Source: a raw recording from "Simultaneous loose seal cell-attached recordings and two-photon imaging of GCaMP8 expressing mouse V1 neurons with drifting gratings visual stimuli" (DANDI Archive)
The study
The authors compare green calcium sensors (jGCaMP8s/m/f, jGCaMP7f, XCaMP-Gf), delivered by AAV to layer 2/3 neurons of mouse primary visual cortex, by two-photon imaging of cell bodies and neuropil while a loose-seal pipette records one neuron's action potentials. The collection was made to test how quickly and sensitively each sensor reports spikes.

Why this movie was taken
It is one recording of many, not chosen for its content. Sensor jGCaMP8f (brighter when calcium rises); lightly anaesthetised male mouse 471994, logged depth 125 µm. Top: fluorescence, fixed contrast, gamma 0.7. Bottom: same field, dF/F against each pixel's 25th percentile in this clip, black -33.8% to white +138.6%. The pipette-recorded pyramidal neuron is about 39% from left, 49% from top of each panel. Pixels 0.39 µm. Imaged at 122 Hz, 30 raw frames averaged per frame (about 0.25 s), so single-spike kinetics are blurred; 0 to 59.53 s, an excerpt. Motion-corrected by the authors and smoothed; no bleaching correction. Full-field gratings (0.05 cycles/degree, 1 Hz) to the contralateral eye, 2 s each, starting at 1.7 s and every 4 s: 180, 225, 315, 315, 270, 315, 180, 45, 225, 90, 315, 225, 90, 45, 135°.

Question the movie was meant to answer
Does fluorescence change in the recorded neuron, other cell bodies or neuropil, when, and with what relation, if any, to the gratings or the recorded neuron's spikes?

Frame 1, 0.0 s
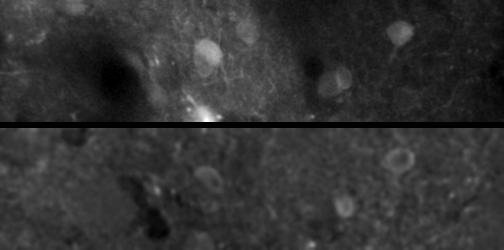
This is a patch of layer 2/3 in mouse visual cortex, where pyramidal cell bodies sit in a neuropil of dendrites and axons crossed by blood vessels, probably the large dark shadows. A spike opens voltage-gated calcium channels; calcium binds the calmodulin part of jGCaMP8f, which brightens, then dims as pumps and exchangers clear the ion. V1 neurons are often tuned to orientation or direction, so the gratings should recruit different cells, while the loose-seal pipette logs one neuron's spikes independently. Its stated position falls where a bright soma overlaps a dimmer one, so either could be the recorded neuron, and only matching fluorescence to the logged spikes can decide.

The first grating is 1.7 s away, so any activity now is not evoked by this series. Most neuropil lies near its baseline, yet the far-right soma and one of the touching pair to its left are modestly raised, as is the bright soma at the recorded site. Their raised rims around weaker centres fit calcium-bound sensor in cytoplasm around the nucleus, probably from spontaneous activity or a decaying earlier response, though a slightly different depth could do the same. An elongated structure beside the left vessel and a soma at the upper-left edge sit below their reference level; lower calcium or a slight focal shift could explain this. The brightest body, cut by the lower edge, barely departs from baseline, so brightness alone does not mean activity.

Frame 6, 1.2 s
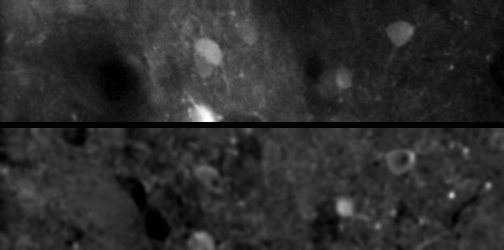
One cell of the touching pair probably has a brief calcium rise before any grating of this series: its signal climbs to a peak near 0.7 s and has partly fallen by 1.2 s, while its partner slips below baseline. Such private, unsynchronised activity would fit spontaneous spiking. Known jGCaMP8f kinetics are fast, so a climb over several hundred milliseconds would imply a train of spikes rather than one.

A slow shift of the tissue through focus is also likely, and it weakens that reading. The active cell loses its nuclear rim and becomes a smaller, filled disc, the structure beside the left vessel and the soma near the recorded site darken, and the far-right cell's process fades. Puncta in the right neuropil brighten and stay bright, so these may be boutons or dendrites entering the plane rather than firing. The bottom-edge soma's rise is equally ambiguous. At the recorded site the bright soma keeps its modest rise and its dimmer partner stays at baseline; neither shows a transient after the single spike logged at 0.1 s.

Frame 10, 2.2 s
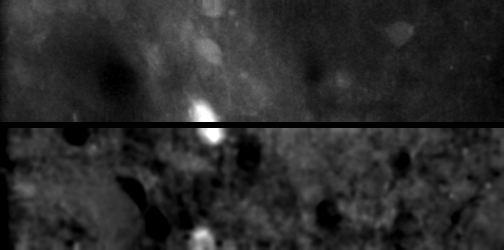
The cortex has probably moved under the microscope, so a different depth is now sampled; this is not good evidence of a response to the 180° grating that began at 1.7 s. Through 2.0 s the cells hold fairly steady, with no clear recruitment in the grating's first few hundred milliseconds. By 2.2 s fine processes and puncta blur away together, the touching pair and far-right soma fade, and more of the lower-edge body comes into view. Calcium entry would not make so many structures vanish at once; a movement of the lightly anaesthetised mouse could.

The soma that seems to appear at the upper edge is probably no new cell. It forms as the lower-edge body is pushed out of the frame, and fits that body's cut part carried across by the image alignment, so its strong dF/F says nothing about calcium.

At the recorded site the bright soma dims and its fainter neighbour nearly disappears, so the single spike logged at 2.1 s cannot be sought in the fluorescence.

The touching-pair cell kept about half its peak rise until 2.0 s, weakening my earlier reading of a brief transient and favouring a focal shift.

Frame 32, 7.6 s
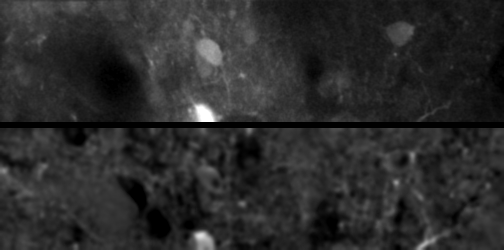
The tissue probably moves through the focal plane again and largely returns, so most of the change over these two grating cycles is sampling, not firing. Cells and processes regain sharpness by 3.2 s, blur again and almost vanish at 4.9 s, between gratings, then recover from 5.9 to 7.6 s. Each time the others fade, the lower-edge body spills over the frame border and reappears at the upper edge, as expected if image alignment wraps its cut part around; it tracks displacement of the tissue, not calcium.

The second recovery overlaps the 225° grating (5.7 to 7.7 s) and could mimic a visual response. At the recorded site the bright soma nearly disappears at 4.9 s and is modestly raised around its rim by 7.6 s, but its dim neighbour and the far-right soma return with it. The two single spikes logged here (2.8 and 3.3 s) fall within the movement, so fluorescence cannot be compared with them.

A branched process at the lower right, probably a dendrite, stands out only at 7.6 s. Puncta near the far-right soma sharpen too, favouring entry into focus, although local calcium entry remains possible. No grating-locked recruitment of somata or neuropil is separable from this motion.

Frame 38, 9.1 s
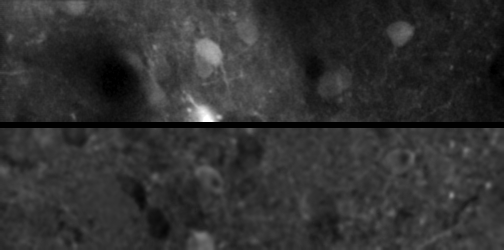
The tissue probably drifts away from its usual plane and then returns while no grating is on (7.7 to 9.7 s), so there is still no separable visual response. Through 8.4 s the far-right soma and the touching pair fade while the dendrite at the lower right stays sharp. From 8.6 s the order reverses: the pair, the soma near the recorded site and the elongated structure beside the left vessel regain signal together as that dendrite fades. Most of the neuropil then settles near baseline.

I called 7.6 s a near-complete return, but these cells were still depressed then, so the plane was still offset.

The lower-edge body loses its strong dF/F as a bright process emerges from it, which fits a new slice through the cell better than calcium clearance alone. The bright soma at the recorded site keeps a modestly raised rim and its dimmer partner returns to baseline, matching a pipette that logs no spike here. A few puncta at the far right brighten from 8.6 s, probably boutons or dendritic segments entering focus, though local calcium entry is possible.

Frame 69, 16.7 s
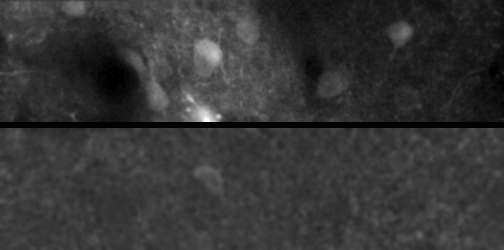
With the tissue now steadier, real calcium signals become easier to separate from motion. During the first 315° grating (9.7 to 11.7 s) the lower-right dendrite probably takes in calcium: it is clearly raised by 10.6 s, strongest at 11.3 to 11.6 s and back at baseline by 12.1 s while nearby somata keep their shape. A scarcely visible soma beyond the far-right soma, with a tapering process, rises alongside it and fades once the grating ends. Both rise again, more weakly, in the repeated 315° grating: the dendrite briefly at 14.0 s, the soma around 14.5 s. A 315° response is therefore possible, but two trials do not establish tuning.

Other cells fire privately in the gap. A second soma at the upper-left edge, which also flared at 9.3 s as the tissue settled, brightens strongly from 12.3 to 12.8 s while its neighbour stays unchanged. A dim, ring-like soma below the far-right soma flashes at 12.5 and again at 13.5 s, about 45 to 50% above baseline. Both fit short spike bursts.

The pipette logs three spikes at 13.2 s. The dimmer body at the recorded site rises by only about 5 percentage points, and the bright soma's rim lifts slightly too, so this does not yet say which is the recorded neuron. The neuropil lifts slightly in the gap, without a field-wide grating response.

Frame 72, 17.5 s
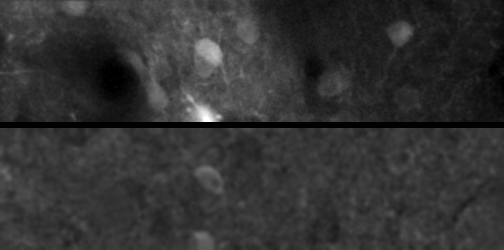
The tissue probably slips slightly through focus just before the 270° grating, which starts at 17.7 s, so nothing here can be a response to it. The cells hold steady until 17.2 s. By 17.5 s the lower-right dendrite drops below its baseline and the far-right soma's process fades, while the lower-edge body, only faintly raised since 17.0 s, gains signal. Opposite changes in separate structures fit a new depth better than calcium entering some cells and leaving others, and this dendrite also faded during the earlier shift around 8.6 s.

At the recorded site the bright soma dips slightly at 17.2 s, then brightens as a fuller rim around a weaker centre. That rim matches sensor in cytoplasm around the nucleus, so a small spontaneous calcium rise is possible, but its timing with the shift keeps focus as an alternative. The pipette logs no spike here and the dimmer body beside it stays flat, so this is not firing of the recorded neuron. Other somata and the neuropil show no comparable rise, so this is not population-wide activity.

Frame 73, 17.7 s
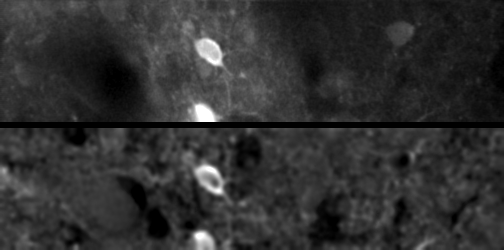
The tissue now moves well out of its usual plane, far more than the slight slip I described, and the bright soma at the recorded site brightens strongly at the same moment. The elongated structure beside the left vessel, the upper-left soma, the soma near the recorded site and the touching pair vanish or fade together, and the lower-edge body changes from a tapering process into a broad soma, so a new depth is being sampled.

The bright soma gains a closed rim around a weaker nucleus and a sharp process from its lower end. Its calcium has probably risen for real, because the tissue showed nearly the same plane at 7.4 to 8.4 s, when this cell was only about 10% above baseline; now it reaches about 75%. That fits a burst of spikes in this cell. The pipette, however, logs no spike between 13.2 and 18.4 s, so this is probably a neighbour, and the recorded neuron is more likely the dimmer body pressed against it, which does not brighten. The rise had begun by 17.5 s, before the 270° grating, which argues against the grating as the trigger. Neuropil shows no general rise.

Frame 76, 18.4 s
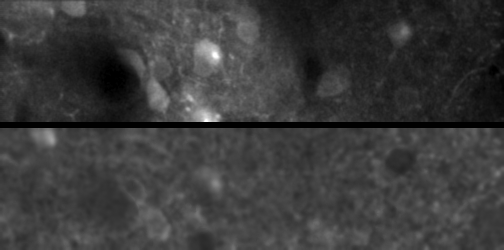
The bright soma at the recorded site probably clears a real calcium load now, seen briefly without much motion in the way. Between 17.7 and 18.0 s it falls from about 75% to 45% above baseline and its rim and process dim, while the lower-edge body, vessel borders and missing cells keep nearly the same appearance. A stable plane makes focus a poor explanation for that drop, and jGCaMP8f dims within a few hundred milliseconds once pumps and exchangers remove calcium. With no spike logged at its onset, this was probably a burst in a neighbour of the recorded neuron. Its onset before the 270° grating, and decline during it, argue against a visual trigger.

From 18.2 s the tissue moves back toward its usual depth: the elongated structure by the vessel and neighbouring somata reappear, and the lower-edge body shrinks. The bright soma is reduced to a small bright spot, probably a part of it still in the plane, so its later decay cannot be measured. The dimmer body, probably the recorded neuron, shows no visible rise at the single spike logged at 18.4 s.

The upper-left soma that flared at 12.8 s brightens again at 18.4 s; calcium or refocusing could explain it. The neuropil lifts by about 13% at the same time, but the far-right soma sits below baseline, so a changed depth may explain much of this.

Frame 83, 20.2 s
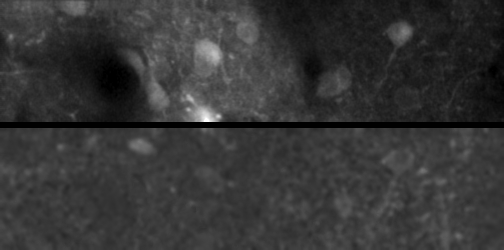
The upper-left soma's fluorescence falls by about a third by 18.7 s and by two-thirds by 18.9 s. The soma near the recorded site stays raised until 19.2 s and the far-right soma stays below baseline, so the plane was not jumping then. This favours the calcium reading of its 18.4 s brightening over refocusing, probably a brief spike burst that was quickly cleared.

The neuropil stays about 13% above baseline until 19.4 s, with sharp puncta on the right, and then subsides. Slow return of the tissue overlaps this, so activity during the 270° grating and a depth change cannot be separated. The return is largely complete by 19.7 s, as the grating ends: the far-right soma loses its deficit and regains its process by 20.2 s, so its slight rise is mostly focus. The bright soma's spot fades by 18.9 s, then the full soma returns only faintly raised. The single spike logged at 19.5 s leaves no visible mark on the dimmer body beside it.

At 20.2 s, about half a second after the 270° grating ended, a small elongated body above the left vessel brightens abruptly while its surroundings hold steady. It is probably a dimly labelled soma taking in calcium; a single frame cannot separate spontaneous activity from an after-response, and motion remains possible.

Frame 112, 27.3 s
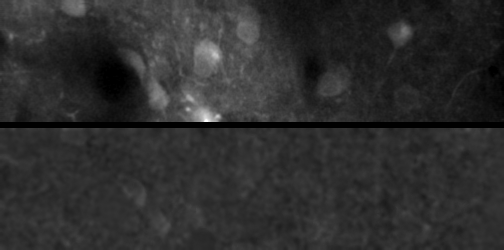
The lower-right dendrite probably takes in calcium again during a 315° grating (21.7 to 23.7 s), now in all three presentations though only briefly in the second. It is faintly raised at 21.4 s, just before onset, and brightens strongly along its length by 22.6 s, but it rises again just after the grating, at 24.8 s, and at 26.3 s during 180°, so its activity is not confined to 315°. The scarcely visible soma beyond the far-right soma rises weakly during this 315° grating too, its third time, and stays flat during 180°, which fits a selective visual response better.

Between gratings, several cells act alone. The right cell of the touching pair rises around 20.4 s, as the small body above the left vessel decays. The far-right soma fills evenly, with the start of its process, at 21.4 s. At 25.3 s, 0.4 s before the 180° grating, the bright soma at the recorded site fills with signal, about 20% above its level just before, and is nearly back by 25.8 s while other cells hold steady. These are probably spontaneous spike bursts.

The pipette logs no spike throughout, so the 25.3 s event again marks the bright soma as a neighbour. The dimmer body stays flat, with no response to 315° or 180°.

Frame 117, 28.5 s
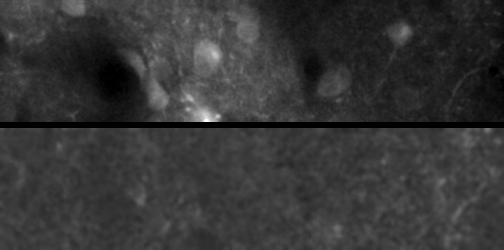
The neuropil probably takes in calcium together now, its first broad rise in this clip that motion does not easily explain. Its signal is flat through 27.6 s, starts to lift around 27.8 to 28.0 s, and is modestly raised across the field by 28.5 s, most on the right, while somata keep their shape and place. Many axons and dendrites active at once would produce this. The rise begins about when the 180° grating ends (27.7 s) and continues with no grating on, so it could be an offset response or a spontaneous network event; one occurrence cannot decide.

The lower-right dendrite brightens along its length at 28.5 s, with patches and puncta around it, so it probably shares this activity. A rise outside any 315° grating weakens the 315° link I raised earlier.

The recorded neuron does not stand out from the neuropil around it, so there is no sign of a burst. Nearby somata likewise show no clear transient.

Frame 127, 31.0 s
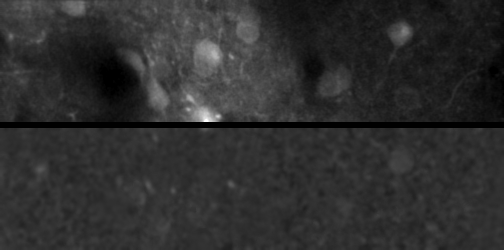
The broad neuropil rise breaks up into brief, staggered signals in individual cells and then subsides, so it probably was a spontaneous network event or an after-response to the 180° grating. By 29.0 to 29.3 s, with no grating on, the small body above the left vessel, one cell of the touching pair and a short process below the far-right soma brighten. All are near baseline by 29.8 s while most somata keep their shape, favouring fast calcium entry and clearance over focus. The far-right soma and its process rise modestly from 29.3 s, before the 45° grating (29.7 to 31.7 s), and fade slowly, so the grating did not start that rise.

The lower-right dendrite, dim again by 29.0 s, brightens at 30.3 s, peaks at 30.5 s and is near baseline at 31.0 s, within the 45° grating. Because 45° and 315° are orthogonal orientations, this further weakens its 315° link; slight focal drift may contribute.

The recorded neuron shows no clear transient, though a punctum beside it is raised from 30.3 s.

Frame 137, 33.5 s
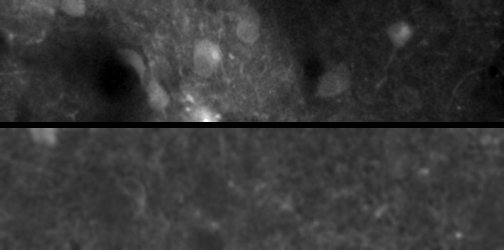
The network probably enters a second broad activity phase with no grating on: neuropil lifts slightly by 33.0 s and more clearly at 33.5 s, about 1.8 s after the 45° grating ended and just before 225° begins at 33.7 s. That timing favours spontaneous network activity, and weakens the offset-response reading of the 28.5 s rise. At 33.5 s the upper-left soma that flared at 12.8 and 18.4 s brightens abruptly while its neighbour stays near baseline, which fits a spike burst in that cell.

Earlier, the lower-right dendrite brightens a second time around the 45° grating, strong at 31.5 s, then fades unevenly to near baseline by 33.5 s. Puncta and the distal process below the far-right soma brighten from about 32.7 s; the lower-edge body dips below baseline, so slight focal drift may contribute.

The recorded neuron stays at or slightly below the surrounding neuropil, so it shows no sign of joining this event with a burst.

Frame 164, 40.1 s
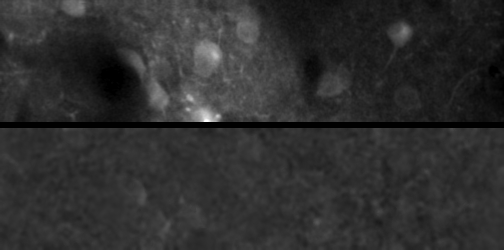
The second network event ends quickly: the neuropil and the upper-left soma are near baseline by 34.4 s, within the 225° grating (33.7 to 35.7 s), so the grating did not sustain or visibly extend it.

The lower-right dendrite then probably takes in calcium three times: around 34.7 s, again at 35.7 to 35.9 s, and most strongly at 37.1 s, between gratings, each time returning to or close to baseline while nearby somata hold their shape. Rises around 315°, 45° and 225°, and in gaps, argue against narrow orientation tuning.

In the same gap, single cells fire in quick succession. The left cell of the touching pair brightens abruptly at 36.4 s, about 35% above its level before, showing a pyramid-like outline. By 36.7 s it has dropped by half and the soma at the upper right of the recorded site lights up, with a small rise in the bright soma next to the recorded neuron. These are probably spontaneous spike bursts, and the neuropil lifts weakly by 37.1 s.

The neuropil lifts by about the same amount at 39.4 s, late in the 90° grating (37.7 to 39.7 s), so such rises are not confined to gaps. That grating recruits no soma, and the dendrite stays flat. The pipette logs no spike here, and the recorded site shows no sign of a burst in the dimmer body.

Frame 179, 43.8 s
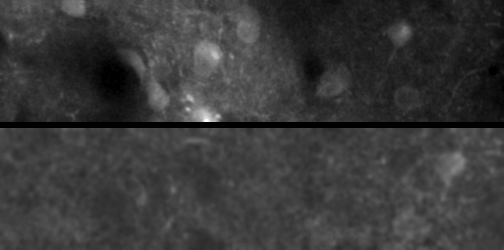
Two individual neurons on the right probably take in calcium in turn around the fourth 315° grating (41.7 to 43.7 s). The dim, ring-like soma below the far-right soma is faintly raised at 41.3 s, peaks at 41.6 s and is near baseline by 42.6 s, while its neighbours hold steady. That fits a brief spike burst, with a start too early for the grating to have triggered it.

The scarcely visible soma beyond the far-right soma then lifts from 42.3 s and strengthens through 43.3 to 43.8 s, about 35% above baseline, showing a tapering process. It also rose in the first three 315° gratings, and stayed at its surround level during 180°, 45°, 225° and 90° since the tissue steadied. Four out of four makes this probably a real, orientation-selective visual response, though its size varies from trial to trial. The lower-right dendrite rises only weakly at 43.0 s, and its activity during other directions leaves it untuned.

Neuropil rises broadly at 43.8 s, about when the grating ends. This keeps an offset response possible alongside spontaneous network activity, though brief movement may contribute. The dimmer body at the recorded site shows no sign of joining.

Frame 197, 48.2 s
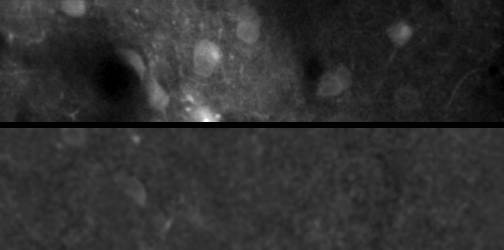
The recorded neuron now fires its longest burst, inside broad neuropil activity that outlasts the 315° grating. The pipette logs 16 spikes from 44.8 to 45.5 s, and the dimmer body at the recorded site brightens from about 7% to 20% at 45.3 s and 31% at 45.5 s, as a rim around its nucleus, then falls to about 13% by 45.8 s. The bright soma overlapping it shows no comparable rise, so the dimmer body is very probably the recorded neuron. Single spikes leave no such mark.

Neuropil reaches about 16% at 44.3 and 45.3 s, and the ring-like soma below the far-right soma flares in the same window, rim first at 45.3 s and more evenly filled at 45.5 s, with a second peak at 45.8 s. All this begins before the 225° grating (45.7 to 47.7 s), so it fits a spontaneous network event; the neuropil stays raised into that grating and is near baseline only by 47.7 s. A process or small body just below the recorded neuron brightens at 44.8 s and again at 47.2 s, the second time without logged spikes, so it probably belongs to another cell.

The soma beyond the far-right soma has quieted by 44.5 s and ignores 225°, as expected from its 315° preference. The lower-right dendrite rises only faintly at 47.2 s. Slight focal drift probably explains the far-right soma's dip.

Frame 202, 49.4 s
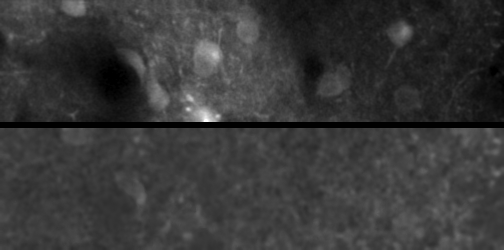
Individual neurons on the right probably fire in brief, separate bursts before the neuropil joins them, all in the gap after the 225° grating (45.7 to 47.7 s). The ring-like soma below the far-right soma lifts at 48.5 s, peaks at 48.7 s, drops by 49.0 s, peaks again at 49.2 s and has mostly faded by 49.4 s. Two rises this fast in an otherwise steady cell fit calcium entering and being cleared twice. Its signal fills the soma evenly from the first peak, so the nuclear lag I proposed earlier is less certain.

The far-right soma and its process rise together at 49.2 s and fade by 49.4 s, probably a small calcium transient. The body above the left vessel flickers at different times (48.2 and 49.0 s), so these cells are not synchronised.

Neuropil rises at 49.4 s, mainly on the right, about 0.3 s before the 90° grating, again favouring spontaneous activity. The recorded neuron shows no clear transient.

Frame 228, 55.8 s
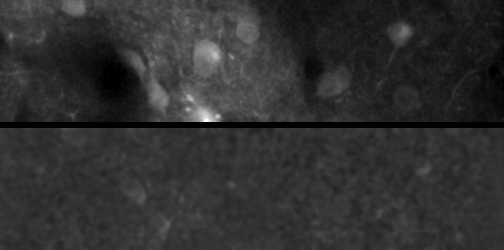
The recorded neuron fires again just after the 90° grating ends at 51.7 s. The pipette logs nine spikes from 51.9 to 52.1 s, four at 52.6 to 52.8 s, then a few more to 53.6 s. Its soma, the dimmer body, jumps from about 3% to 30% in the frame at 51.9 s, first as a bright rim and then more evenly filled, which fits nuclear calcium lagging; it has partial second rises near 52.9 and 53.6 s and settles by about 54 s. The bright soma pressed against it stays flat. The decay outlasts jGCaMP8f's single-spike kinetics, as continued spiking and the sensor's use-dependent slowing (PMC12045362) would produce.

The ring-like soma below the far-right soma rises in the same frame and peaks at 52.2 s, so the two were probably driven together. Neuropil lifts by about 8% at 51.9 s and repeatedly to 53.6 s, fitting a spontaneous phase or an offset response to 90°. An earlier neuropil rise at 49.4 to 49.7 s had faded during that grating, which drew no somatic response.

Within the 45° grating (53.7 to 55.7 s) the ring-like soma flares once at 55.1 s, neuropil rises again around 54.9 s, and the lower-right dendrite lifts weakly. The recorded neuron logs no spike and returns toward baseline, so 45° does not drive it. At 55.8 s the field is quiet, apart from a small body or process beside the far-right soma.

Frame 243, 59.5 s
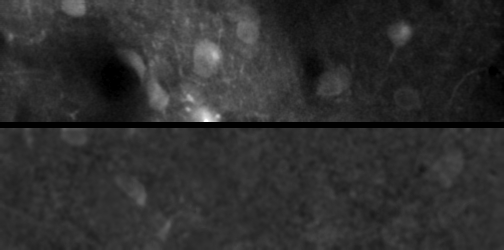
The recorded neuron fires a short burst between gratings, 0.9 s after the 45° grating ended: the pipette logs four spikes at 56.6 s, and its soma lifts in that frame from about 3% to 17% above baseline as an outlined body, fading by 57.1 s. A process or small body just below it brightens far more at 56.6 s. It also did so at 47.2 and 50.2 s without logged spikes, and not during the 51.9 s burst, so it probably belongs to another cell.

The ring-like soma follows, rising at 56.8 s and peaking at 57.1 s, as neuropil lifts by about 7%. Once more it is active within a few hundred milliseconds of the recorded neuron's burst, and these starts precede the 135° grating (57.7 s), favouring spontaneous network activity.

The neuropil stays raised to 57.8 s, in the first moments of the grating, when the lower-right dendrite also brightens, and both are at or near baseline by 58.3 s. The scarcely visible soma beyond the far-right soma lifts faintly from 58.1 s and stays slightly raised to 59.5 s. Since it rose in every 315° grating, the same orientation with opposite drift, it probably prefers this orientation, with a weaker response to 135°. The sustained rises of the vessel-side structure and upper-left soma probably reflect slow focal drift.

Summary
Spikes let calcium into layer 2/3 neurons and their processes; it binds jGCaMP8f, which brightens, then dims as pumps and exchangers remove it. Until about 10 s, and again at 17.5–20 s, the cortex moved through the focal plane, making cells fade or appear together and hiding possible activity. In steadier periods, signals were brief and mostly private to single cells. The recorded neuron is very probably the dimmer of two overlapping somata: it brightened with its logged bursts at 44.8–45.5, 51.9–53.6 and 56.6 s. The brighter soma flared at 17.5–18.0 and 25.3 s without logged spikes, so it is a neighbour. An upper-left soma flared near 12.5, 18.4 and 33.5 s. The ring-like soma below the far-right soma flashed at 12.5 and 13.5 s, then repeatedly from 41.6 to 57.1 s. A lower-right dendrite rose often from 10.6 to 37.1 s and weakly later. Neuropil rose modestly, most for 43.8–47 s; by 59.5 s it was quiet.

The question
Yes for all three compartments. The recorded neuron's fluorescence follows its bursts: about 25 percentage points for 9 or 16 spikes, 13 for four and 5 for three, within about 0.25 s for the shorter bursts. Isolated single spikes left no clear mark, as expected when jGCaMP8f decays within a 0.25 s frame (PMC12045362). Its bursts fell in gaps between gratings, so no visual drive to it is seen. One soma, the scarcely visible one beyond the far-right soma, rose in all four 315° gratings (10.6, 14.5, 22.6, 43.8 s) and weakly at 135°, but not for other directions once the tissue was steady: probably orientation-selective. The dendrite rose around 315°, 45°, 225° and in gaps, without clear tuning. No population-wide response locks to the gratings; many somatic flares fell in gaps or began before onset.

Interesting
1. One dim soma out of the field follows the 135/315° orientation, five presentations out of five. In other work, anaesthesia spares orientation selectivity but weakens direction selectivity (PMC4338011). Confidence is moderate: rises are small and 135° came once. Test: more trials of all eight directions in a stable plane.

2. The ring-like soma flared with each of the recorded neuron's three late bursts (45.3, 51.9–52.2, 56.8–57.1 s), though also alone at 41.6 and 55.1 s. They may share network input; synapses between them cannot be inferred. Confidence is high in the timing, low in the cause. Test: spike-triggered averages over the full recording, with neuropil removed.

3. Neuropil rose in many gaps (28.8, 33.5, 37.1, 44–45, 49.7, 52.6 s) but also during gratings (39.4, 46.5, 54.9 s), and a time-shift comparison does not separate the two reliably. Spontaneous events, offset responses and release from suppression remain open; 18.4–19.4 s is confounded by motion. Test: many trials with variable gaps and blanks.

